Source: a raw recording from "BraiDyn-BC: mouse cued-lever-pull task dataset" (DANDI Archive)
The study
25 mice were trained over 15 sessions to pull a lever with the right forelimb after a tone for water, while calcium activity across the dorsal cortex was imaged together with behaviour. The same mice were also imaged at rest and, under anaesthesia, during sensory stimulation. The collection was made to relate cortex-wide activity to movement and learning; nobody chose this clip for its content.

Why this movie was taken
It is a resting-state recording after training day 15. A head-fixed, awake, satiated male (VGluT1-Cre::Ai162, 129 days old) gets no tones or water but can pull the lever. GCaMP6s in excitatory neurons is imaged through the intact skull and reports population activity, not single cells. Left panel: blue-excited fluorescence. Right panel: blue minus violet dF/F against each pixel's 25th percentile, -3.6% (black) to +25.7% (white); some blood-flow signal may remain on vessels. Olfactory bulbs at top, visual cortex at bottom, left hemisphere on the left. Each frame averages 9 raw frames (about 0.3 s); 59.4 s shown from a longer recording. Scale not recorded. Lever pulls: 28.3, 36.2, 37.2-37.4, 47.9-48.2, 51.1, 51.5-51.9, 52.4-52.8, 59.2 s. No licks. Body movement exceeded the session average in the 2 s bins covering 12-14, 28-30, 36-40, 48-54 and 58-60 s.

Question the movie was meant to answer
How does activity across the dorsal cortex vary during uncued rest, where, and does it relate to spontaneous movements or lever pulls?

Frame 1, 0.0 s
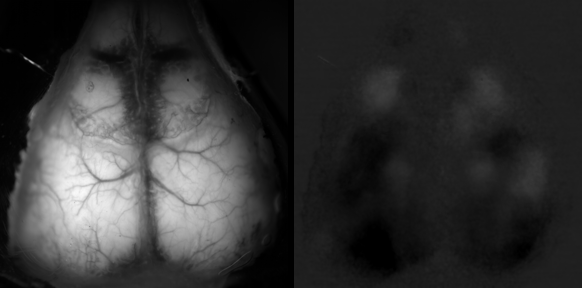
The excitatory neurons of this mouse's dorsal cortex carry GCaMP6s, which brightens when firing and synaptic input raise intracellular calcium. Through the intact skull each pixel pools many cell bodies and processes, and the sensor's slow decay smooths fast spiking. The hemispheres lie behind the olfactory bulbs, with frontal motor areas in front, somatosensory areas in the middle and to the sides, retrosplenial cortex along the midline and visual cortex at the back. Thalamic input, long-range and callosal connections and neuromodulators linked to arousal couple these areas, so in other awake mice even uncued activity is patterned, often bilaterally, and rises strongly with movement. With tones and water absent, the recording asks what this trained cortex does on its own and around self-initiated lever pulls.

At this moment the cortex is quiet but not uniform, and no pull or above-average movement is logged. Both frontal motor regions are modestly active, as are a fainter mirrored pair in medial parietal or hindlimb-trunk somatosensory cortex, which suggests coupling across the midline. Right lateral somatosensory cortex, probably near the barrel field, is active without an equal left partner. Visual cortex on both sides sits near the bottom of its range, so its neurons are relatively silent.

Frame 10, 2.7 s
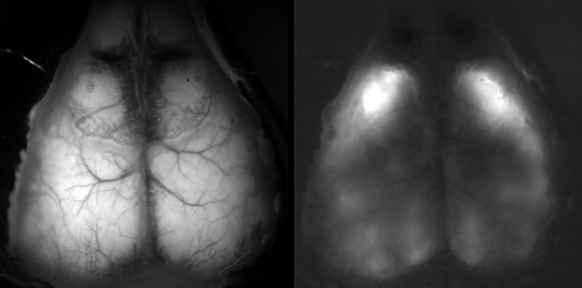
Excitatory populations at the front and back of the cortex are taking turns. Frontolateral motor cortex and the adjoining lateral somatosensory strip fire together in both hemispheres by 0.6 s, then subside by 1.2 s. By 1.8 to 2.4 s, activity has moved to posterior somatosensory and visual cortex, while the frontolateral areas fall to the bottom of their range. By 2.7 s the frontal areas fire again, more strongly than before, and posterior cortex stays moderately active, including paired patches near the midline at the back. Visual cortex's earlier silence was therefore a passing state.

The near-mirror symmetry suggests callosal coupling or shared thalamic and neuromodulatory drive. The frontal jump within about 0.3 s is too fast for blood flow to be the main cause, although vessels standing out at 1.8 to 2.4 s suggest some residual. No pull, lick or above-average movement is logged, so this is probably internally generated, synchronised activity of quiet wakefulness. Small facial movements remain possible.

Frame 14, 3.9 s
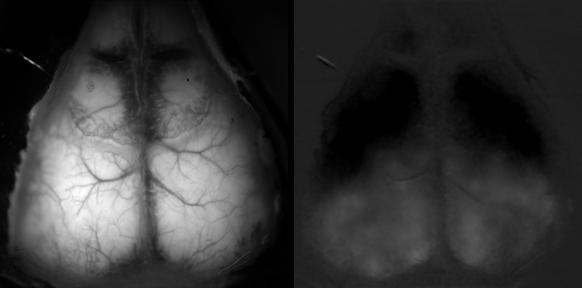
Frontolateral motor cortex and the adjoining anterior somatosensory strip have switched off together in both hemispheres, going from the top of their range to the bottom in about 1.2 s. More medial and central sensorimotor tissue reaches baseline first and the frontolateral core is still above it at 3.3 s, but core and margins both lose half their signal in about 0.4 s. The core therefore seems to lag only because it started higher. Firing probably stopped almost together across the territory, as when recurrent excitation collapses into a synchronised pause through adaptation, inhibition or loss of thalamic drive. Baseline is each pixel's 25th percentile, so the dark state at 3.9 s means unusually low activity rather than proven silence, and delayed blood flow may deepen it.

Posterior somatosensory and visual cortex weaken to about half their 2.7 s level, while retrosplenial cortex mostly holds; their patches merge into a broader, more even field with a small rebound at 3.6 s. "Taking turns" therefore overstated it: here the large swing is frontal, with little posterior rise. With no pull or above-average movement logged, this second frontal fall supports a recurring internal rhythm.

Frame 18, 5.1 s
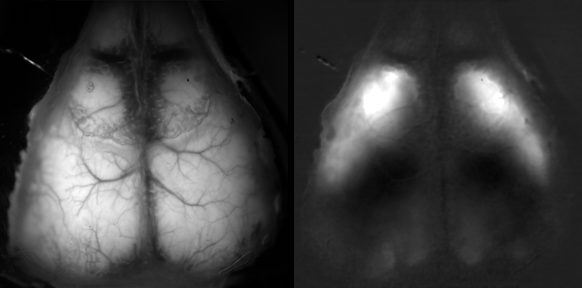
Frontolateral motor cortex has reignited in both hemispheres, going from the bottom of its range to the top in 1.2 s. By 4.2 s its core is only back near baseline, while a compact right lateral somatosensory patch is already about 2.5% above it without an equal left partner, so the hemispheres share the event but not every local trigger. The core builds slowly to 4.8 s, then surges by 5.1 s as the anterior lateral somatosensory strip joins in. That acceleration fits recurrent excitation recruiting neighbours once the network recovers from its pause.

Below-baseline signal shifts back from frontal to medial parietal or hindlimb-trunk cortex, and posterior cortex dims, leaving faint patches near the midline. This partly restores the front-back opposition I had played down, perhaps through inhibition or residual blood flow.

Frontal bursts at about 0.6, 2.7 and 5.1 s suggest a rhythm of 2 to 2.5 s. No pull, lick or above-average movement is logged, but the territory probably includes mouth and jaw areas, so small orofacial movements could contribute.

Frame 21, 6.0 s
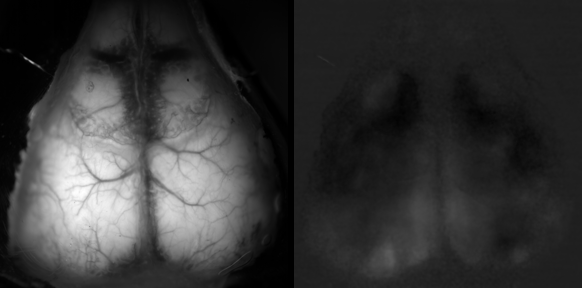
Frontolateral motor cortex and the anterior lateral somatosensory strip have ended their third burst together, falling from the top of their range to near or below baseline in 0.9 s. The steepest drop comes by 5.4 s, while the active territory keeps its shape, so firing probably stopped across it almost at once and the later fading is largely calcium and sensor decay. The somatosensory strip is nearly gone by 5.7 s, and at 6.0 s the medial frontal margins and lateral strip lie below baseline while a faint left motor core remains. Core and margins again halve at the same rate, in about 0.3 s, so the core outlasts them only because it was driven hardest.

As the front fades, medial parietal cortex recovers from its dip and retrosplenial cortex rises modestly by 5.7 s. A posterior visual patch also strengthens, more on the left than the right. The front-back alternation is therefore real but lopsided, probably from competing network drive, with some blood-flow contribution possible. No pull or above-average movement accompanies it.

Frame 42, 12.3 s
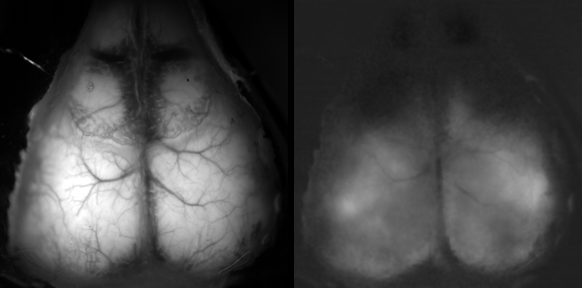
Much of the mouse's cortex has switched from frontal-lateral bursting to a broad state spanning somatosensory, medial parietal, retrosplenial and visual areas. A right lateral somatosensory patch again leads, active by 6.3 s just before a weaker left partner. After a weak bilateral frontolateral event near 7.8 s, motor cortex and lateral somatosensory cortex, probably near the barrel field, rise together at 9.6 s and are strongly active to 10.5 s while lateral visual cortex sits below baseline. At 11.4 s the motor areas have faded, more on the left, while both lateral patches persist. Posterior cortex starts rising at 11.7 to 12.0 s, and by 12.3 s it is bright and frontolateral cortex is back at baseline.

This switch falls around the start of the first bin of above-average movement (12-14 s), without a pull. Arousal-linked input plus whisker and body feedback probably drive it, though 2 s bins cannot show which came first. Vessels stand out, but a rise this fast is probably mostly neuronal. The front-back swing is therefore not always mainly frontal, as I had suggested.

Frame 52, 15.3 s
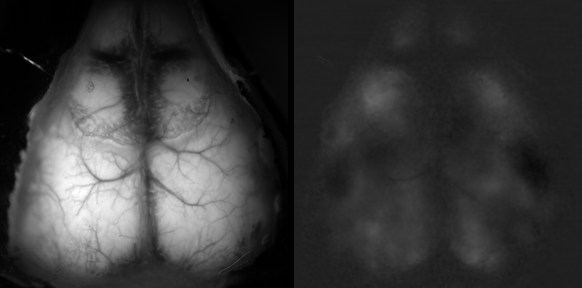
The movement-associated posterior state peaks and collapses, and activity returns to frontal motor cortex. By 12.6 to 12.9 s firing sharpens into mirrored oblique bands, from medial hindlimb-trunk to lateral somatosensory cortex, probably including posterior barrel field, consistent with body and whisker feedback. Frontolateral cortex meanwhile sinks below baseline, reaching its low by 13.8 s, so movement did not excite the whole cortex; competing network drive or inhibition could suppress it, with delayed blood flow deepening the dip.

The bands dim quickly between 13.2 and 13.8 s, near the end of the movement bin. A right somatosensory patch stays brighter than its left partner to 14.7 s, again showing local asymmetry. The low signal shifts from frontal to more lateral somatosensory cortex while frontal tissue recovers from its lateral core at 14.4 s; by 15.3 s both sides are modestly active, the left more so. This gap of nearly 5 s after the 10.5 s frontal activity shows that the 2 to 2.5 s rhythm I proposed is not fixed. Both olfactory bulbs, below baseline while the bands peaked, are above it by 15.0 s, perhaps from sniffing or slow blood flow.

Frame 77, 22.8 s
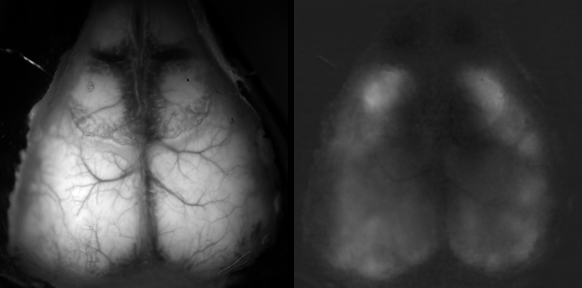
The cortex goes through another front-back swing, this time without above-average movement, and ends with both ends active at once. After near-quiet at 16.5 s, most of the cortex rises together at 17.1 s, frontolateral and somatosensory areas alike; frontolateral cortex then drops out, leaving at 17.7 s a posterior somatosensory band, stronger on the right, and a weaker visual field. This resembles the 12-13 s state, so I tied that pattern too closely to movement; internal or thalamic drive can probably produce it too, though small whisking could escape the movement measure.

Frontolateral motor cortex recovers by 18.6 s beside a small right posterolateral patch, probably lateral visual cortex, then bursts with the anterior somatosensory strip, peaking at 20.7 s and again at 21.9 s. Lateral somatosensory activity then reaches further back, especially on the left, and by 22.2 to 22.5 s lateral somatosensory and visual cortex have risen on both sides. At 22.8 s these are already easing, while medial frontal tissue has dimmed around a persistent core and central sensorimotor cortex stays low. Frontal and posterior networks can therefore overlap, which argues against strict mutual suppression. The olfactory bulbs stay modestly raised to about 19 s and then fade.

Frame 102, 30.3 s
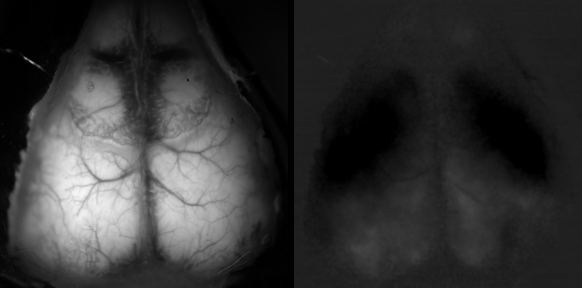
The cortex produces a strong frontal burst without a pull, then a posterior sensory response around the first logged one. After a smaller burst at 23.1 s, frontolateral motor cortex and the anterior somatosensory strip jump to the top of their range on both sides at 24.0 s while central sensorimotor cortex falls below baseline. The burst is gone by 25.2 s, leaving patches stronger in left lateral somatosensory and visual cortex, and the frontal territory stays at its lowest level from 25.8 to 26.4 s. With no above-average movement logged, this burst is unlikely to be a pull command. At 27.0 s a left lateral somatosensory focus and a left medial frontal focus, on the side opposite the pulling limb, light briefly, but they are gone by 27.6 s, before the pull.

Frontal cortex is only weakly active at 27.9 s, before the 28.3 s pull. In the 28.2 s frame, which spans the pull, nearly the whole cortex rises, frontal areas included; the front then falls as mirrored somatosensory bands and a weaker visual-retrosplenial field peak at 28.8 s. The right forelimb pulled, yet the left hemisphere does not dominate, so whole-body feedback and arousal probably contribute more than a forelimb-specific signal. By 30.3 s the bands have collapsed and the low signal has spread back into lateral somatosensory cortex, probably through inhibition or withdrawn drive, perhaps deepened by delayed blood flow.

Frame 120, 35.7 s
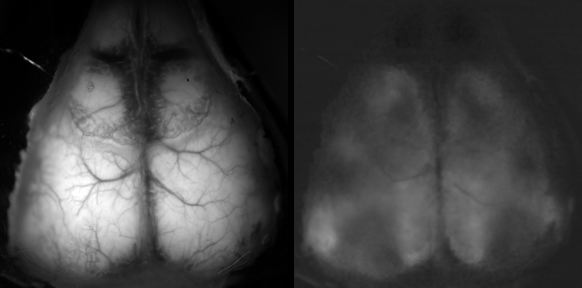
The cortex recovers from its post-pull low, makes a modest frontal burst, then enters a broad active state more than 0.5 s before the 36.2 s pull. Frontal motor cortex is weakly active from 30.6 s, joined at 31.2 s by a right lateral somatosensory focus, then nearly quiet at 32.1 s. From 32.7 s frontolateral motor cortex and the lateral somatosensory strip fire on both sides, with a second crest at 34.2 s, while medial posterior cortex stays low. They fade by 34.8 s, and a right posterolateral patch, probably lateral visual cortex, brightest near 33 s, fades with them.

At 35.4 s frontal, parietal, retrosplenial and left posterolateral cortex rise together. By 35.7 s the front is already falling while the back keeps climbing, with the strongest focus in left posterolateral cortex and central visual cortex lagging. This breadth suggests arousal-linked or pre-movement drive rather than a forelimb command, although small movements late in the bin could be hidden and residual blood-flow signal may contribute. Because this rise precedes the logged pull, pull feedback alone, which I stressed at 29.1 s, cannot explain all posterior activation.

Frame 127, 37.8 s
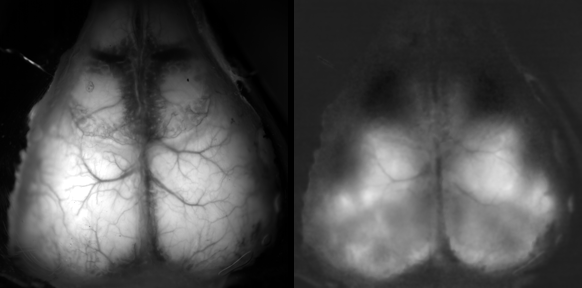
The cortex turns its broad pre-pull activation into a strong, sustained somatosensory state spanning two logged pulls. At 36.0 s visual and posterolateral cortex have risen further, more on the left, while frontal cortex is already dimming. Around the 36.2 s pull, mirrored bands from central limb-trunk to posterolateral somatosensory cortex climb steeply, through 36.6 s, and remain at about 15 to 19% through 37.8 s, past the 37.2-37.4 s pull. Left posterolateral drive therefore comes first, perhaps arousal-linked, with body and whisker feedback probably building the bands. Repeated movement probably sustains them, though slow GCaMP6s decay helps.

The central field rises earlier and more strongly on the right, ipsilateral to the pulling limb, again favouring whole-body movement or postural signals over a right-forelimb response. The second pull is followed by a further rise of only about 2 to 3% on top of the sustained state, so the pulls barely separate. The frontolateral motor cores sink about 1% below baseline and the anterior lateral strip stays only a few percent above it, so these pulls proceed without a frontolateral burst; inhibition or withdrawn drive is possible.

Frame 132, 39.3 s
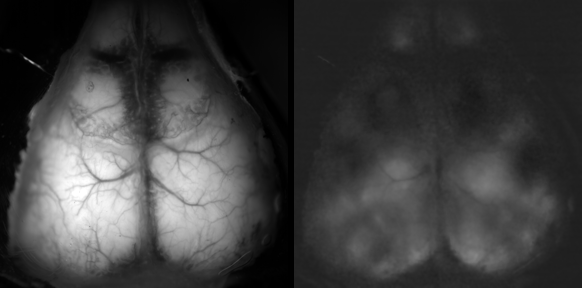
The somatosensory bands wind down after the second pull, and the olfactory bulbs rise. The bands hold near their peak through 38.1 s, then fade steadily on both sides. Their outline shrinks from its anterior and lateral margins, leaving a small left medial focus and a broader right central field by 39.3 s. Such smooth fading over about a second fits a sharp drop in firing followed by slow GCaMP6s decay. The 38-40 s bin still has above-average movement, but cannot show whether movement stopped first. Retrosplenial and right visual cortex keep about 60% of their 38.1 s signal at 39.3 s, the limb-trunk fields under 50% and the posterolateral bands and left visual cortex only about 40%, so part of the posterior network outlasts the bands.

Frontolateral cortex stays below baseline until both cores return to it by 39.3 s, probably as inhibition lifts or drive returns. Both bulbs rise from 38.7 s, the left more, while the bands fall, as they did after the 12.9 s bands. Sniffing could drive their VGluT1-expressing mitral and tufted cells, but breathing was not reported, and the lag of several seconds behind the bands would also suit slow blood flow.

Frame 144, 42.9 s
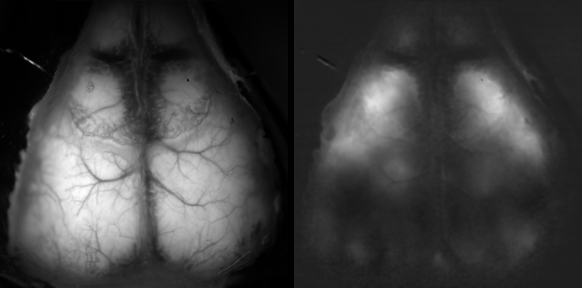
The cortex leaves its movement-associated state and, after a brief lull, returns to the bilateral frontolateral burst. The somatosensory bands are mostly gone by 39.9 s, as frontolateral cortex rises weakly on both sides, but this first rise stalls. At 40.5 s lateral somatosensory cortex drops below baseline in both hemispheres, probably from withdrawn drive or inhibition; a second small frontal rise at 40.8 s also fails, and by 41.4 s activity is low over most of the cortex. Frontolateral cores then ignite by 41.7 s, and the anterior lateral strip strengthens as the burst builds to 42.9 s, consistent with recurrent recruitment once the network recovers. Above-average movement ended with the 38-40 s bin and no pull is near, so the burst again looks internally generated.

Posterior cortex falls meanwhile, leaving faint lateral visual patches. A small left hindlimb-trunk focus persists throughout without an equal right partner, suggesting a local input. The olfactory bulbs hold a plateau from about 39.9 s to 42.6 s and have only begun to ease by 42.9 s, so their signal outlasts the logged movement by nearly 3 s.

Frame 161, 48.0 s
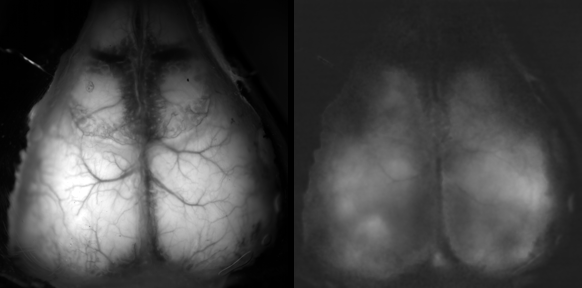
The cortex holds its frontolateral burst, passes through a brief lateral somatosensory event, then switches to a broad active state around the 47.9-48.2 s pull. Frontolateral cortex is still strongly active at 44.7 s, about 3 s after ignition and after several crests, so these bursts need not collapse within a second; continued or repeated drive probably sustains this one. As it fades by 45.6 s, mirrored lateral somatosensory foci, probably near the barrel field and stronger on the right, stand out beside weaker hindlimb-trunk patches. Whisker input or internal drive could produce them.

Frontolateral cortex rekindles modestly by 47.1 to 47.4 s while visual cortex is below baseline. This precedes the pull, but similar bursts without pulls argue against reading it as a command. At 47.7 s somatosensory, retrosplenial and visual areas begin rising together while the front is still active. By 48.0 s they are brighter, with foci in right lateral and left posterolateral cortex, and frontolateral cortex is fading but still above baseline. This repeats the 35.7 s pattern of overlap followed by frontal decline, supporting arousal or whole-body movement drive, although the order of rise and pull is unresolved here because the 47.7 s frame probably spans the pull's start.

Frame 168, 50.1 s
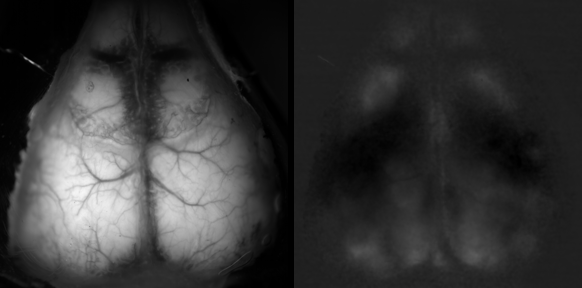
The broad state around the pull narrows into mirrored somatosensory bands, then gives way to a frontolateral rebound. The bands peak at 48.3 to 48.6 s, just after the pull ends. The right is already strong at 48.0 s and the left catches up, so feedback from whole-body movement remains likely, with GCaMP6s lag delaying the peak. Frontolateral cortex falls to its lowest level by 49.2 s while the bands fade through 49.5 s; lateral visual and medial posterior patches outlast them.

Both frontolateral cores then jump from far below to above baseline between 49.5 and 49.8 s. That speed points to synchronous re-excitation rather than blood flow. By 50.1 s, the low signal has moved back into central and lateral somatosensory cortex, probably as inhibition or withdrawn drive follows the bands.

The olfactory bulbs rise faintly as the bands fade, the left first, as at 39.3 s. Sniffing is again possible but unrecorded. The bands collapse although the 2 s bins log above-average movement throughout, so average movement alone does not set their activity.

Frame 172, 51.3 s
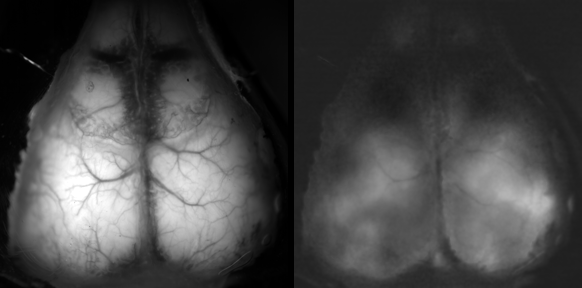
The cortex abandons its short frontolateral rebound and re-enters the posterior somatosensory state around the 51.1 s pull. Frontolateral cores stay weakly active through 50.4 s while lateral somatosensory cortex sinks to its lowest level. In the 50.7 s frame the cores have faded and somatosensory and visual areas begin to rise together, at most about 0.4 s before the logged pull. Mirrored limb-trunk to posterolateral bands then climb steeply to 51.3 s, with weaker visual and retrosplenial activity, while motor cortex lies near baseline.

As at 35.7 s, the early rise points to arousal or whole-body movement before the lever moves, with pull feedback probably adding to it. Above-average movement is logged throughout, so earlier movement could also have triggered it. The right band is again stronger, especially laterally, whereas left anterior lateral somatosensory tissue rises less, arguing against a right-forelimb-specific response. Reactivation within about a second of such a deep low suggests that the pause is readily overridden by fresh drive rather than a long refractory period.

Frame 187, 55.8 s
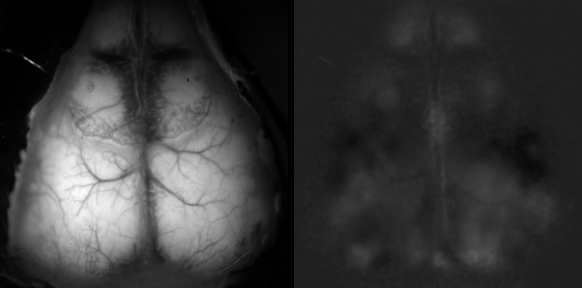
The mouse's cortex sustains its strongest paired somatosensory bands through two more pulls and the clip's largest movement, then quiets as the movement bout ends. From limb-trunk to posterolateral somatosensory cortex, both bands are near the top of their range at 52.2 and 52.8 s, spanning the 51.5-51.9 and 52.4-52.8 s pulls. Repeated body and whisker feedback plus arousal probably keep them firing, with GCaMP6s blurring the separate pulls. The right side remains broader, and right visual cortex reaches about 18%, nearly twice the left, but a compact left limb-trunk focus is equally intense, so a contralateral limb contribution, which I discounted too firmly, could be embedded in the bilateral response.

The bands ease by 53.4 s and drop most between 54.3 and 55.2 s, after the bout's last above-average bin. As before, low signal passes from frontolateral to lateral somatosensory cortex, deepest on the right, while faint frontolateral cores return by 55.8 s. Small posterior visual-area patches outlast the bands, and both olfactory bulbs rise faintly. The midline over the sagittal sinus brightens with this movement and only partly fades. It is probably mostly vascular, since in other mice locomotion quickly lowers haemoglobin in the large midline veins [PMC11931294].

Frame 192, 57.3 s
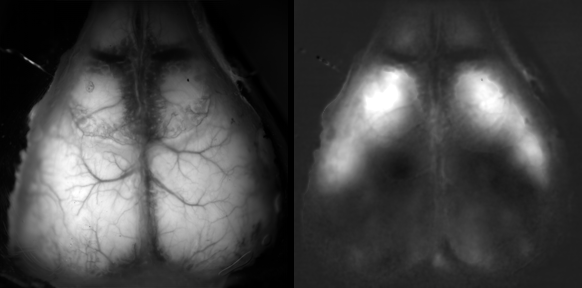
The mouse's frontolateral network returns after the movement bout as two rapid bursts. Frontolateral motor cortex and the anterior lateral somatosensory strip jump together in both hemispheres from near-quiet at 55.8 s to strong activity at 56.1 s, hold to 56.4 s, and are only weakly active by 57.0 s. They then reignite by 57.3 s, with the motor cores at the top of their range. With less build-up beforehand than at 5.1 s, each rise takes about 0.3 s, as expected if shared thalamic or callosal drive recruits a network already primed; faint cores, clearer on the left, precede both.

The onsets are only about 1.2 s apart, so these bursts can recur faster than the 2 to 2.5 s I first proposed. Central sensorimotor cortex dims during the first burst but is darkest at 57.0 s, after it, suggesting lagging inhibition, withdrawn drive or blood flow rather than moment-by-moment suppression by the front. The olfactory bulbs climb to their highest level of the clip, about 3 to 4%, several seconds after the bands peaked. No pull or above-average movement is logged, which favours internal generation of the bursts, though small orofacial movements remain possible.

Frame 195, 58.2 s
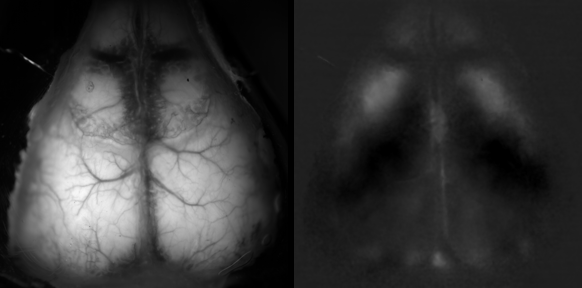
The frontolateral network ends its second rapid burst, and a low state spreads through the somatosensory cortex behind it. Motor cores and the anterior lateral strip dim together in both hemispheres through 57.6 and 57.9 s, halving in about 0.4 s in core and margin alike, as expected if firing stops almost at once and GCaMP6s decays. The strip is gone by 58.2 s, while smaller motor cores barely change after 57.9 s, so some residual drive probably maintains them.

Below-baseline signal deepens in central sensorimotor cortex and extends laterally, reaching the back end of the right strip that was strongly active at 57.3 s. Recently excited tissue therefore joins the low state, which fits adaptation or lagging inhibition; withdrawn thalamic drive or delayed blood flow could contribute, since midline vessels stand out. The 58-60 s bin logs above-average movement, but posterior cortex shows no broad rise yet, about 1 s before the 59.2 s pull.

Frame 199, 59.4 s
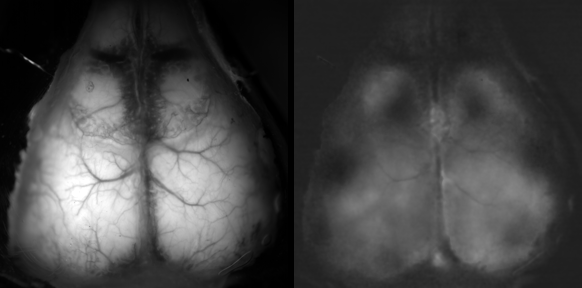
The mouse's cortex goes from a deep somatosensory low to a broad active state around the last pull, at 59.2 s. Through 58.8 s the low signal deepens and spreads laterally in both hemispheres. The motor cores fade by 58.5 s, so the residual drive I inferred there was short-lived. They partly recover at 58.8 s, then surge by 59.1 s as visual, retrosplenial and posterior somatosensory areas rise together, the right more strongly. By 59.4 s central somatosensory cortex has also recovered, with a right lateral and a left posterolateral focus, while the motor cores dim and medial frontal tissue stays low.

Such a fast, widespread rise, with surface veins staying dark against brightening tissue, points to neurons under shared arousal or movement-related drive. Frame averaging leaves its order relative to the pull unresolved. As at 28.2, 35.4 and 47.7 s, front and back are active together as the posterior rise begins and the front then falls while the back climbs, so frontal suppression probably follows posterior recruitment rather than permitting it. The clip ends before any somatosensory bands sharpen.

